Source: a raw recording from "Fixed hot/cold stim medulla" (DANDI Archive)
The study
The authors ask how neurons of the medulla represent hot and cold. Live larval zebrafish are imaged while the water flowing past them is warmed and cooled.

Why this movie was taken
It is one of many; planes through the hindbrain were recorded one after another, each during its own run of the same roughly 18 min temperature sequence. Nobody chose it for what it shows. It is plane index 11 of fish 72 (5 days post fertilisation, nac -/-; Elavl3-H2B:GCaMP6s), aimed at the medulla; neighbouring regions may be included. One grey panel: each small spot is a neuronal nucleus, brighter when its neuron is active. 171 frames, 0-1068 s, each a 6.3 s average of 15 raw frames, so faster changes are blurred. Pixels 0.893 µm (field about 400 µm), smoothed, fixed contrast, gamma 0.75. No motion or bleaching correction; the focal plane can drift, fine speckle is photon noise, and the picture may be rotated or mirrored. Approximate water temperature (°C): 24.8 at start; cools to 19.7 (35-80 s); 24.8 by 108 s; 29.8 by 163 s; 33 at 217-227 s; cools to 20.2 (314-409 s); 18.4 by 498 s; 24.4 by 545 s; 31.3 by 664 s; cools to 25.8 (735-810 s); 19.1 by 926 s; 27.4 by 1007 s; 25.7 by 1053 s; 28.9 at end.

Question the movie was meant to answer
Does nuclear fluorescence in this plane change with water temperature, and if so, where and when relative to warming and cooling?

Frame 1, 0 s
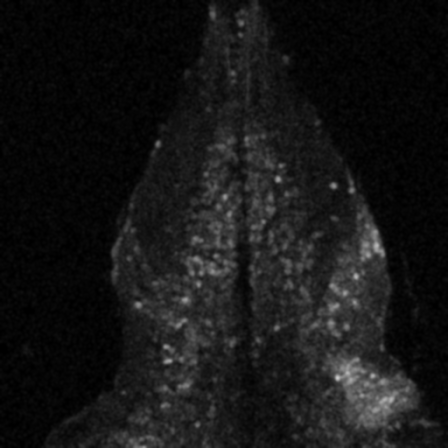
The medulla is filmed here as a population of neurons whose nuclei carry a calcium sensor. Spikes let calcium into the cell, some reaches the nucleus, and H2B-GCaMP6s brightens, then fades over several seconds. Two columns of nuclei flank the dark midline. The darker lateral territories, sparse in nuclei, are probably neuropil, where axons and dendrites meet. The tapering end is probably the caudal medulla continuing into spinal cord, and the broad end is rostral. The dense, bright cluster on one rostrolateral side may be cerebellar or another neighbouring population. It lacks an equally bright partner, so the plane is probably tilted and cuts the two sides at different depths.

In other larval zebrafish work, trigeminal neurons carry heat signals into the hindbrain, where circuits separate warming from cooling and sustained from transient responses, and help set swimming. The experiment asks whether these cells follow absolute temperature, its direction or rate of change, or neither.

The water is now near 24.8 °C, before the first cooling. Most nuclei are dim, with scattered brighter ones medially and laterally. A single frame cannot separate ongoing firing from strong sensor expression, so this is only the reference against which cold and heat responses can be judged.

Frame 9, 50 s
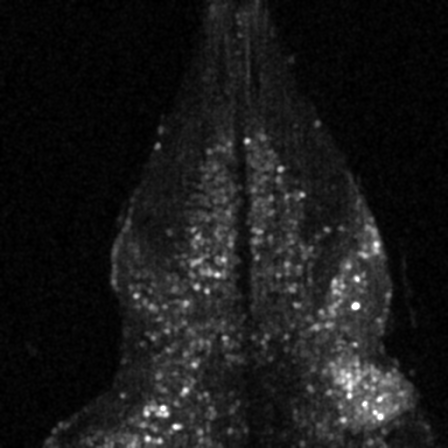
Early cooling coincides with wider recruitment of hindbrain neurons. By 44 s, and more clearly by 50 s, many nuclei brighten together in the dense rostrolateral cluster, in the rostral group on the opposite side and, more weakly, in the medial columns. Cooling began near 35 s, so cold-sensitive input, possibly relayed from trigeminal neurons, may be raising their firing. Swimming or arousal could do the same, and one cooling ramp cannot separate these.

Not all activity follows the cold. One nucleus lateral to the column opposite the dense cluster is already bright at 6 s, peaks around 25-31 s and dims by 44-50 s. It was active before cooling, and its decline could be cold suppression or simply the end of a spontaneous bout. A lateral nucleus just caudal to the dense cluster also lights up before cooling, by 25 s, but stays bright.

Different nuclei come into view between 0 and 6 s because the focal plane shifts, so 6 s is the better baseline.

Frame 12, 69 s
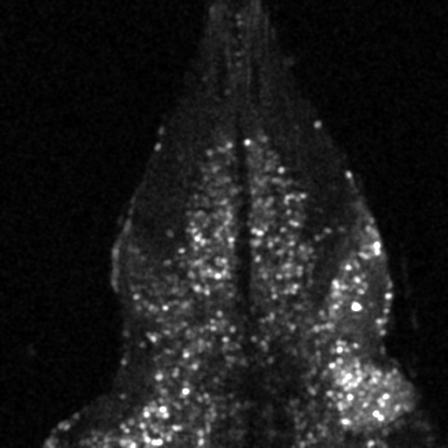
The hindbrain becomes steadily more active as the water nears its first cold minimum. The average signal climbs in every frame and by 69 s is about 50% above the start, with both medial columns, the rostral groups, the lateral group and the dense cluster rising together. A smooth gain across whole regions fits cold-driven firing, with calcium accumulating in slow nuclear sensors, better than a simple exchange of cells in focus.

Depth does change somewhat. The tissue shifts by about a micrometre and the longitudinal striations of the caudal medulla fade, so some individual nuclei probably only came into focus. The spots that appear along the outer edge of the head do not settle the matter: the sensor is neuronal, so they may be peripheral sensory neurons that also respond.

Cells that can be followed agree with a real rise. The bright lateral nucleus just caudal to the dense cluster remains bright, and two adjacent nuclei farther caudally on that flank brighten by 57 s and stay bright. They could be cold-driven, though a small depth change could contribute. Rewarming should show whether these neurons fade.

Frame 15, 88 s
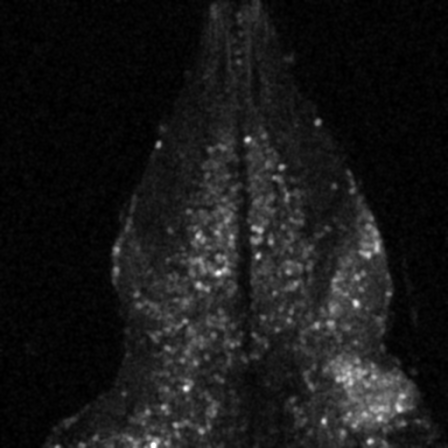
Rewarming, which begins near 80 s, coincides with a broad loss of hindbrain signal, probably in large part because cold-driven firing stops. The population is at its brightest at 75 s, then loses about a quarter of its signal by 88 s, when the water has regained only about 1.5 °C. Both medial columns, the rostral groups, the lateral group and the dense cluster dim together. In the medial columns much of the same pattern of nuclei remains recognisable at lower brightness, as expected if the same cells lose calcium, and a fall over two frames suits a sensor that fades over several seconds.

Movement contributes too. The tissue shifts about 2 µm caudally between 75 and 88 s and the caudal striations return, so some nuclei, which are only a few micrometres across, probably left focus.

The bright lateral nucleus stays strong through 82 s, then dims by 88 s; the adjacent pair on the flank weakens more gradually. One nucleus beside the midline instead brightens by 82 s. Cold-driven firing that stops on rewarming is therefore the leading reading, but a single rewarming during a depth change does not prove it.

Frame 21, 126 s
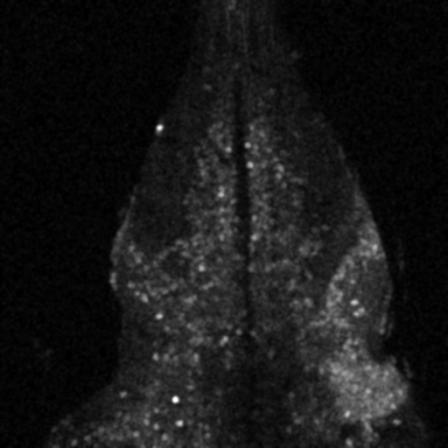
With the first rewarming over, the hindbrain settles into sparse, mixed activity at a steady temperature near 24.9 °C. From 88 to 107 s, as the water returns to that level, bright medial nuclei disappear, the dense rostrolateral cluster loses distinct bright nuclei, and the midline gap extends caudally. The tissue shifts a further 2 µm caudally over those frames, so the last part of this fading cannot be assigned cleanly to cold-driven firing shutting off.

From 113 s the tissue drifts back slowly, and single cells can be matched between frames. Opposite the dense cluster, one rostral nucleus is faint at 113-119 s and strongly bright at 126 s, while its surroundings barely change. That probably reflects a burst of firing. The water has been steady since about 108 s, so warming is not the immediate drive, and a spontaneous or swim-related bout is more likely. Two nuclei just caudal to the dense cluster brighten more gradually, while a medial nucleus bright at 107 s fades by 119 s. These mixed changes show how much single neurons fluctuate here without a temperature change.

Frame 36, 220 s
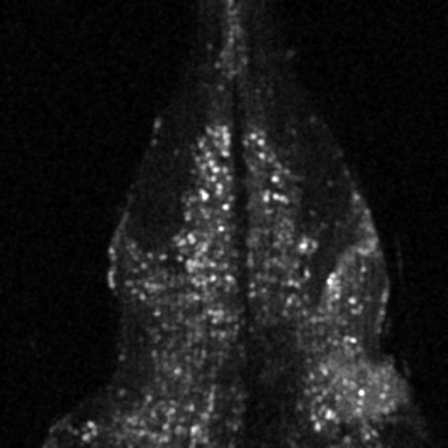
Strong, bilateral activation of hindbrain neurons appears near the peak of heat, after a long period of only sparse activity. The water warms to 29.8 °C by 163 s, eases to 28.8 °C by 196 s, then climbs to 33 °C. Between 138 and 201 s the medial columns stay dim while individual cells flare briefly: a medial pair at 170-176 s, then several nuclei in the dense rostrolateral cluster at 188-195 s, mostly gone by 201 s. These flares came while the water was easing slightly near 29 °C, so warming itself was not driving them. The rostral nucleus bright at 126 s is lost by 157 s as the water warms, though focus also changed.

The medial columns begin to brighten at 214 s, and by 220 s, near 33 °C, many of the same nuclei are bright in both, especially caudally. Depth has shifted again, since new nuclei appear toward the spinal cord and a skin-edge spot fades. Yet a small lateral group visible throughout also brightens, so calcium probably rose in at least some cells. This late onset suggests a response to strong heat, or heat-evoked swimming that recruits motor circuits and moves the tissue; cooling should help test whether it tracks heat.

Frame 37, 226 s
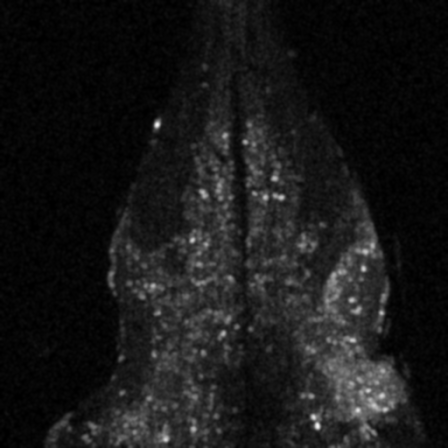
The widespread bright state of the medulla collapses within one frame, while the water is still near its 33 °C peak, so these neurons do not show a sustained response to heat. Most of the bright nuclei in both medial columns are gone. The skin-edge spot has returned, the textured tissue toward the spinal cord has faded, and the midline gap reaches farther caudally, so the plane has largely moved back. Nuclear calcium normally clears over several seconds, so displacement probably explains much of this loss. The strong bilateral activation I described at 220 s was therefore at least partly a brief change in which cells were imaged, perhaps during a heat-evoked swim or struggle.

Some neurons can still be matched. A short transverse row in the column on the dense cluster's side and a pair opposite stay bright but dimmer, so they are better candidates for real recent firing. In the small lateral group, the brightest nucleus falls to its neighbours' level, consistent with a brief burst or a residual depth difference.

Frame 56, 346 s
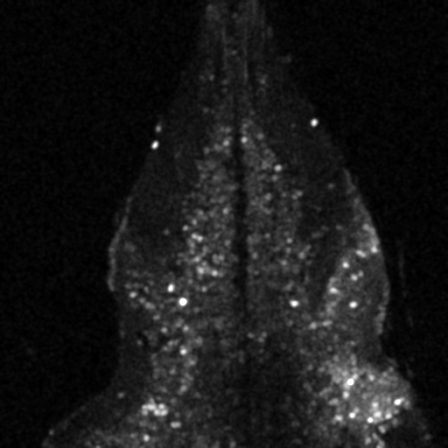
Cooling brings the clearest candidate response so far. From 245 to 308 s the hindbrain stays mostly quiet and the activity left from the heat peak dies away, so it did not outlast the heat for long. The plane drifts slowly meanwhile, as skin-edge spots exchange. Cooling starts near 314 s. By 327 s a few nuclei in the dense cluster and the medial column opposite begin to brighten, and by 346 s many stand out.

Most telling are two nuclei at matching positions across the midline: both are faint at 327 s and very bright at 346 s, while the surrounding texture barely changes. They are probably paired neurons that fired together, although brighter skin-edge spots suggest some depth change.

The dense cluster's brightening early in both coolings strengthens the cold-input idea from 50 s. The water is probably still warmer than at the start, so falling temperature may matter more than absolute cold. A swim bout could also recruit both sides.

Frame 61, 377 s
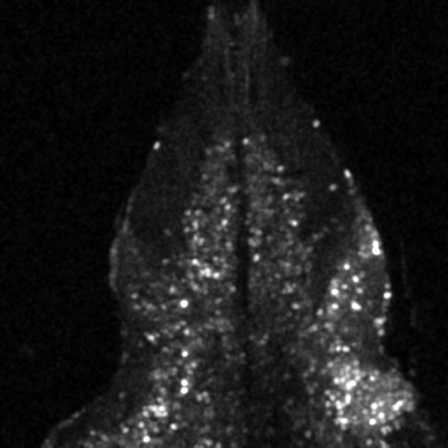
Hindbrain neurons on both sides keep gaining calcium signal as the water cools toward its starting temperature, and part of this recruitment may come from a change in focal plane. The population rises only slowly until 358 s, when faint striping suggests the fish moved. By 364 s, nuclei brighten in the dense cluster, the lateral group just caudal to it and the rostral group opposite, while spots appear along the skin edge and the most caudal medial nuclei fade. The edge spots may mark a depth change, but they could also be neurons themselves.

Steadier cells are more convincing. One bright nucleus in the lateral group strengthens and holds through 377 s, and two adjacent nuclei nearer the dense cluster emerge at 371-377 s. Prolonged cold-driven firing could explain this, as could slow drift.

The two matched nuclei now diverge: the one on the dense cluster's side dims progressively, while its counterpart stays bright. Firing may have stopped in one, or it may have left focus, so I was too quick at 346 s to call them a probable functional pair.

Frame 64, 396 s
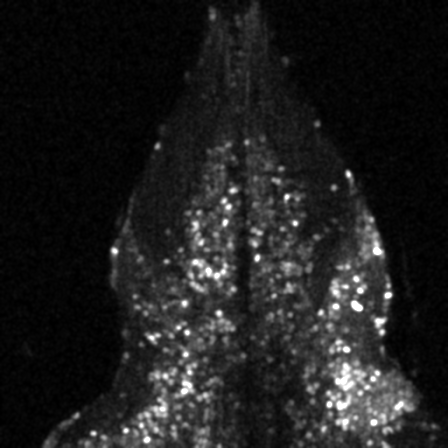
Hindbrain neurons keep gaining calcium signal as the water cools past its starting temperature to about 22 °C, although a few cells fade. The average signal rises in every frame from 377 to 396 s, by about a fifth in all. By 390 s, more nuclei stand out in the rostral medial tissue, in the small group bordering the dense cluster and in the rostral group opposite. Depth may contribute: a spot appears on the skin edge opposite the dense cluster and strengthens by 396 s, while a more caudal skin spot and the most caudal medial nuclei fade. The tissue itself, however, shifts by less than a micrometre.

The brightest lateral-group nucleus appears larger and stays intensely bright, and one near the midline on the opposite side emerges steadily, while a bright nucleus beside the midline barely changes. These gradual gains probably include continued firing in the cold. In contrast, a bright nucleus opposite the dense cluster begins to dim, as does one in the lateral group. They may have adapted, responded only to early cooling, or left focus. Rewarming without a matching depth change would separate these.

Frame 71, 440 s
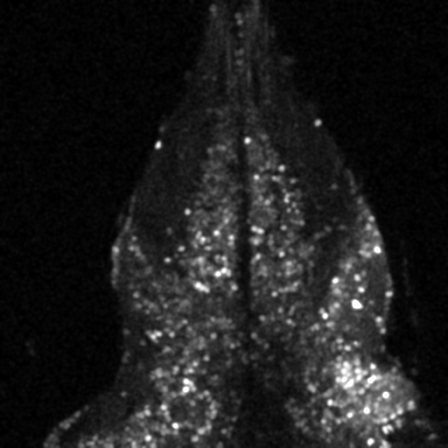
The broad calcium signal in the medulla begins to subside although the water is still getting colder, so absolute cold alone does not explain it. Both sides stay bright through 408-415 s, then many nuclei in the medial columns, the rostral group and the lateral group look dimmer from 427 to 440 s. The fast cooling ramp ended near 409 s and cooling then slowed sharply, so neurons driven by the rate of cooling would behave this way, as would adapting ones.

Depth also changes, however. Between 415 and 427 s, lateral skin-edge spots weaken, more caudal ones strengthen, and a ring of nuclei emerges in the rostral group opposite the dense cluster, so some cells were probably lost from focus.

Individual cells differ. The bright nucleus beside the midline, on the dense cluster's side, holds until about 415 s and then fades. The brightest lateral-group nucleus stays bright throughout, through sustained firing or strong sensor expression. A nucleus at that group's medial border instead brightens by 427 s, then weakens slightly.

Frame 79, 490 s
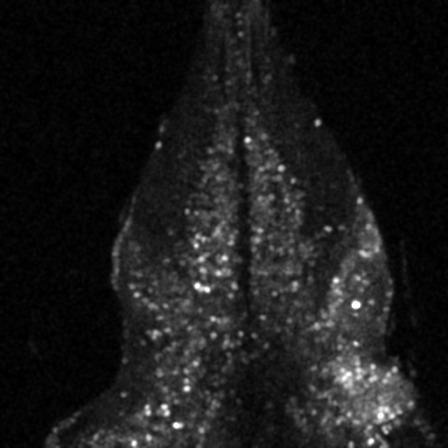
Neurons in the dense cluster and neighbouring lateral group keep losing calcium signal as the water creeps toward its coldest point, about 18.5 °C. This again argues against a population that simply tracks absolute cold. It fits better with input that responded to the earlier fast cooling, or adapted to it, although deep cold could also depress firing generally. The dense cluster still holds many sharp, bright nuclei at 446 s but becomes dimmer and more diffuse through 490 s. The nucleus at the lateral group's medial border fades by about 459-465 s.

Slow depth drift accounts for part of this: a skin-edge spot fades by 459 s, nuclei emerge toward the spinal cord, and the rostral ring opposite gives way to a different set of bright nuclei.

Not every cell declines. The brightest lateral nucleus persists while its neighbours fade, and an adjacent pair in the opposite medial column also stays bright. Sustained cold-driven firing or high sensor expression could explain either; rewarming should help distinguish them.

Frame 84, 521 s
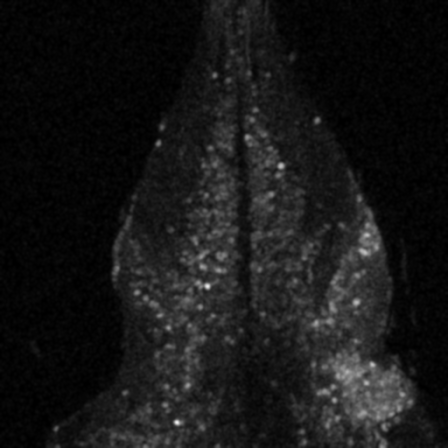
Rewarming brings a broad fall in calcium signal within seconds, as in the first rewarming. The hindbrain looks much the same through 503 s, then both medial columns, the dense cluster and the lateral group dim progressively from 509 to 521 s. The water is still only about 21 °C, colder than at the start, so the decline fits withdrawal of cold-driven input, or inhibition by warming, better than a simple readout of cold.

The brightest lateral nucleus is the strongest case: it holds through 503 s, weakens slightly at 509 s and is faint by 521 s, yet stays recognisable. Strong sensor expression alone therefore no longer explains its brightness. In the opposite medial pair, the lateral member fades while its neighbour persists, which suggests cell-specific change.

Depth is again a rival explanation. Nuclei emerge toward the spinal cord, a skin-edge spot beside the lateral group fades, and the tissue shifts slightly caudally, much as at 88 s, so part of the dimming is probably displacement.

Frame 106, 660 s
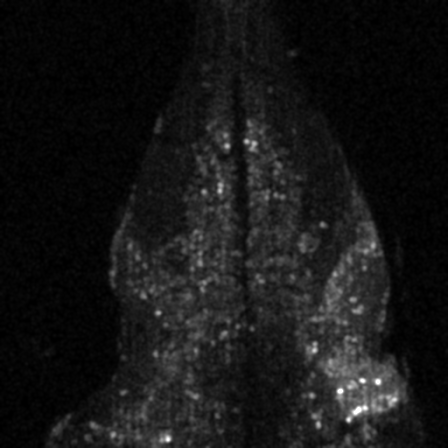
Hot water now coincides with a second sudden burst in the dense rostrolateral cluster, after a warming that otherwise recruited little. The interval opens with a different event: at 528 s, near 22 °C, both medial columns, one cell of a ring-shaped lateral group and the lateral margin flash for one or two frames while the tissue jumps and blurs, then settle by 540 s. This looks like the 220 s flash, so a struggle that moves the plane, perhaps with motor firing, can produce such a state without hot water.

From 547 to 635 s the cluster is diffuse, with only one or two bright nuclei at a time. Nuclei along its rostral edge light up by 653 s, about 29.5 °C, and by 660 s roughly ten are intensely bright. Cluster cells also flared at 188 s near 29 °C, so a heat threshold around 29-31 °C is possible, although that earlier flare came while the water eased. Striping suggests movement, so swimming could be the actual drive, especially if this is cerebellum. Depth shifts too, as a caudal skin-edge spot vanishes by 660 s.

The lateral nucleus I read as losing cold drive at 521 s stays far below its cold level in this warmer water, with only a small rise at 591-616 s.

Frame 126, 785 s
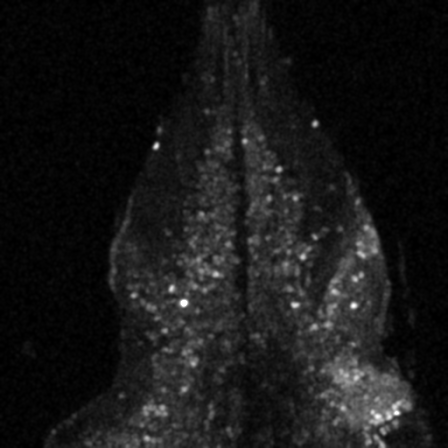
Neurons on both sides of the hindbrain regain calcium as cooling resumes, after a quiet hot period. The dense cluster's burst is almost over by 678 s, and the cluster stays diffuse through 741 s, so its firing did not last through the heat. Several of its nuclei then flare at 766 s, about 30 s into cooling, and fade by 785 s, leaving others bright at its rostrolateral edge. A burst during cooling weakens the heat threshold I proposed at 660 s; intermittent swim- or arousal-related firing fits better.

More sustained gains occur elsewhere. A recognisable lateral-group nucleus, dim at 722-741 s, brightens through 785 s, as do two nuclei at roughly matching positions across the midline, much like the pair at 346 s. The water is probably still warmer than at the start, so falling temperature is again a better candidate than absolute cold. Focus still competes: skin-edge spots exchange and spinal striations strengthen by 785 s.

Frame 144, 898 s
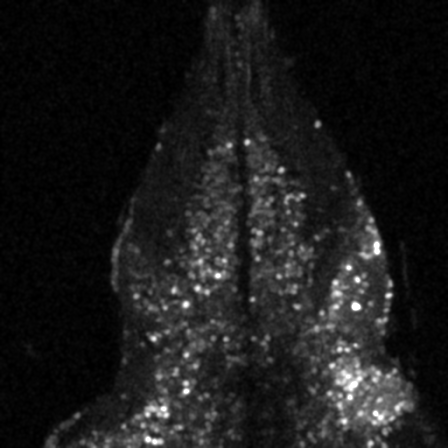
Hindbrain neurons show a third wave of cold-associated recruitment, and it begins when fast cooling resumes. From 810 to 869 s the water cools only slowly, from about 26 to 24.5 °C, and the population loses a little of its earlier gain. Once cooling speeds up near 869 s, the average signal rises in every frame, and by 898 s, near 22 °C, many nuclei stand out in the dense cluster, the lateral group, the medial columns and the rostral group opposite. The pause and restart tie the recruitment to brisk cooling, perhaps only once the water is near or below its starting temperature.

Skin-edge spots beside the lateral group sharpen too, while spinal striations blur, much as in earlier coolings. The tissue shifts by about a micrometre, so cooling may move it as well as drive neurons.

The brightest lateral nucleus is better evidence. It brightens by 880 s, although the nearby skin edge and surrounding cells then look much as they did at 804 s. Its calcium probably rose, through cold input or a swim-related bout. Of the matched nuclei I called sustained at 785 s, the one on the dense cluster's side fades, returns at 861 s and weakens again while its counterpart stays bright, so the two are not simply yoked.

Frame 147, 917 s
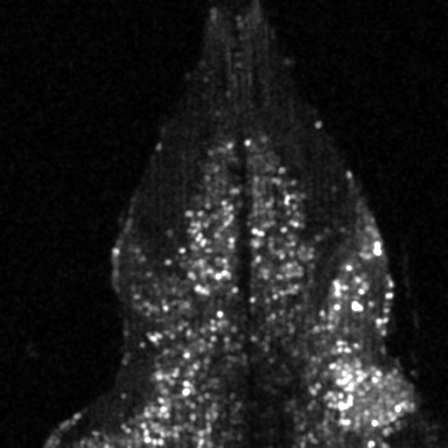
The hindbrain becomes highly active as the third cooling nears its minimum, now about 20 °C, and both medial columns gain more bright nuclei. Between 905 and 911 s, a bright nucleus lateral to the column opposite the dense cluster disappears while another appears nearer the midline on that side. Faint striping then suggests the fish moved, so depth may have changed. The same lateral nucleus, however, also faded at about this temperature late in the second cooling, so it may fire only during early cooling.

A close pair beside the midline, on the dense cluster's side, is better evidence of rising calcium. It brightens from 905 s, before that jump, and keeps strengthening through 917 s, while a nucleus just rostral to it hardly changes. Continued cold input could drive these cells, as could swim-related firing. The dense cluster's medial edge gains nuclei too, less securely.

The brightest lateral nucleus holds throughout, as it did in the second cooling. Because the water is still cooling quickly, falling temperature and absolute cold cannot yet be separated.

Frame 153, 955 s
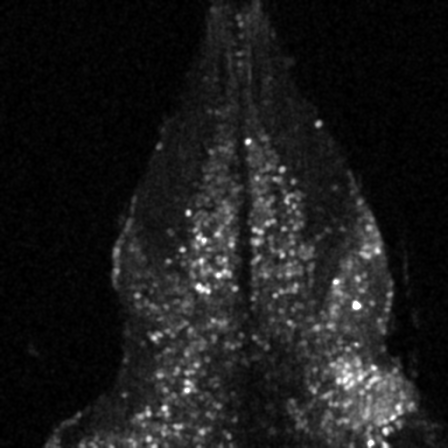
Hindbrain neurons lose part of their calcium signal as soon as the fast cooling ends, although the water stays at its coldest, near 19 °C. The population is brightest at about 924 s and roughly 15% dimmer by 955 s. The medial edge of the dense cluster and several lateral-group nuclei hold through 924 s, dim by 930-936 s and are clearly fainter by 942 s. The second cooling ended the same way, with signal falling from 415 s when the ramp slowed. Neurons that adapt to cold, or that respond to falling temperature, would both behave like this.

Depth explains less of this fade than of some earlier ones. Skin-edge spots beside the lateral group fade and spinal striations strengthen, but the medial columns keep nearly the same pattern of bright nuclei while dimming.

The loss is also partial and selective. A bright rostral row in the medial column opposite the dense cluster persists, the close pair beside the midline weakens only gradually, and the brightest lateral nucleus stays strong. By 955 s the signal has almost levelled off, still about 40% above its value before this cooling, so some neurons keep responding to steady cold.

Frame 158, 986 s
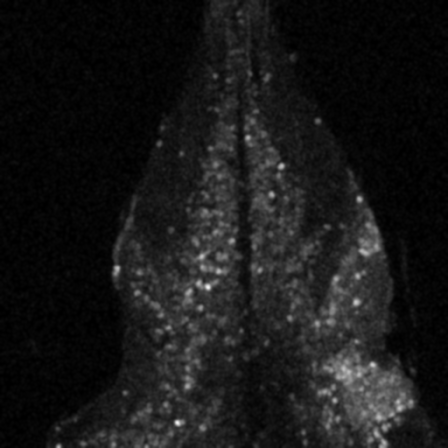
Hindbrain neurons hold their remaining calcium signal through the cold plateau, then dim within about 15 s of rewarming, which begins near 971 s. Both medial columns and the lateral group change little through 974 s, fade slightly at 980 s and lose many bright nuclei by 986 s, when the water has reached only about 22 °C, still colder than at the start. The dense cluster becomes diffuse over the same frames. This is the third rewarming to bring such a fall, so loss of cold-driven input, or inhibition by warming, is the leading explanation.

The brightest lateral nucleus makes the comparison sharpest. It stays strong to 974 s, weakens slightly at 980 s and is faint at 986 s. It dimmed near 21-22 °C in both earlier rewarmings as well, by 88 s and by 521 s.

Depth remains a partial rival. By 974 s nuclei emerge toward the spinal cord and a skin-edge spot beside the lateral neuropil sharpens, though the medial columns are then still bright. The tissue shifts about 2 µm by 986 s, a skin-edge spot on the opposite side brightens, and much of the nuclear pattern survives at lower brightness. A transverse row opposite the dense cluster dims but stays recognisable.

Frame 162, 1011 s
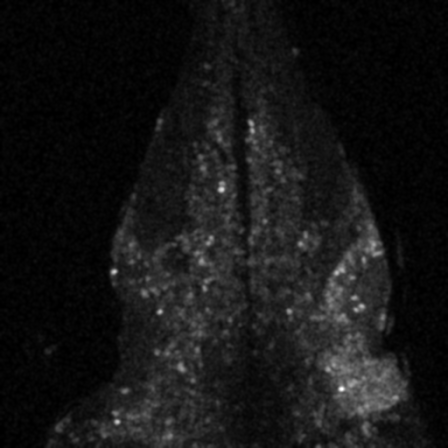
Displacement of the hindbrain, rather than firing, dominates as the water reaches its last warm plateau, near 28 °C. Warming is still fast at 993-999 s and ends only at about 1007 s. Little changes at 993 s, but at 999 s the tissue jumps sideways and blurs, then returns by 1005 s, probably a struggle or swim. Afterwards, spinal nuclei and striations fade, skin-edge spots disappear, and a rounded group of nuclei emerges at the lateral border of the medial column on the dense cluster's side. The loss of bright medial nuclei by 1011 s therefore cannot be read as heat inhibition.

A few neurons probably do change their firing. A pair beside the midline, opposite the dense cluster, brightens by 1011 s while its surroundings dim, and two or three lateral-group nuclei gain signal together. Movement-related drive or warming could explain these, though depth remains possible. The dense cluster stays diffuse apart from isolated nuclei, without the bursts seen in hotter water, but this milder peak does not test a threshold near 29-31 °C.

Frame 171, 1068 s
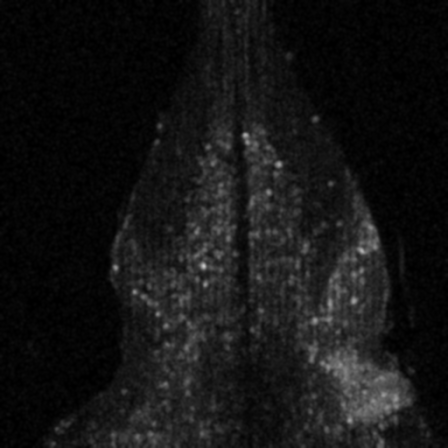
Neurons of the dense rostrolateral cluster fire another burst, this time during mild cooling. The cluster is diffuse at 1018 s, several nuclei are intensely bright by 1030 s, just after cooling begins, and they stay bright through 1049 s before dimming at 1055 s, as warming resumes, and disappearing by 1068 s. Calcium probably rose, because the ring-shaped group, the lateral-group trio and the medial pair look much the same at 1018 and 1030 s. A few rostral nuclei opposite also flare from 1024 to 1043 s. The water is only about 26-28 °C, so the heat threshold I proposed at 660 s is not required. Bursts during both warming and cooling fit intermittent swim- or arousal-related drive better, although changing temperature may trigger it.

The later losses are less certain. The ring and medial pair fade from 1043 s while skin-edge spots exchange, and by 1068 s spinal striations return and striping suggests movement. This mild cooling, which stays above the starting temperature, brings no population-wide gain. The broad recruitment grew strong only as the water cooled to its starting temperature and below, and it faded within seconds of each rewarming. An adapting response to cold is therefore the best account of it, although temperature-linked displacement keeps individual cells uncertain.

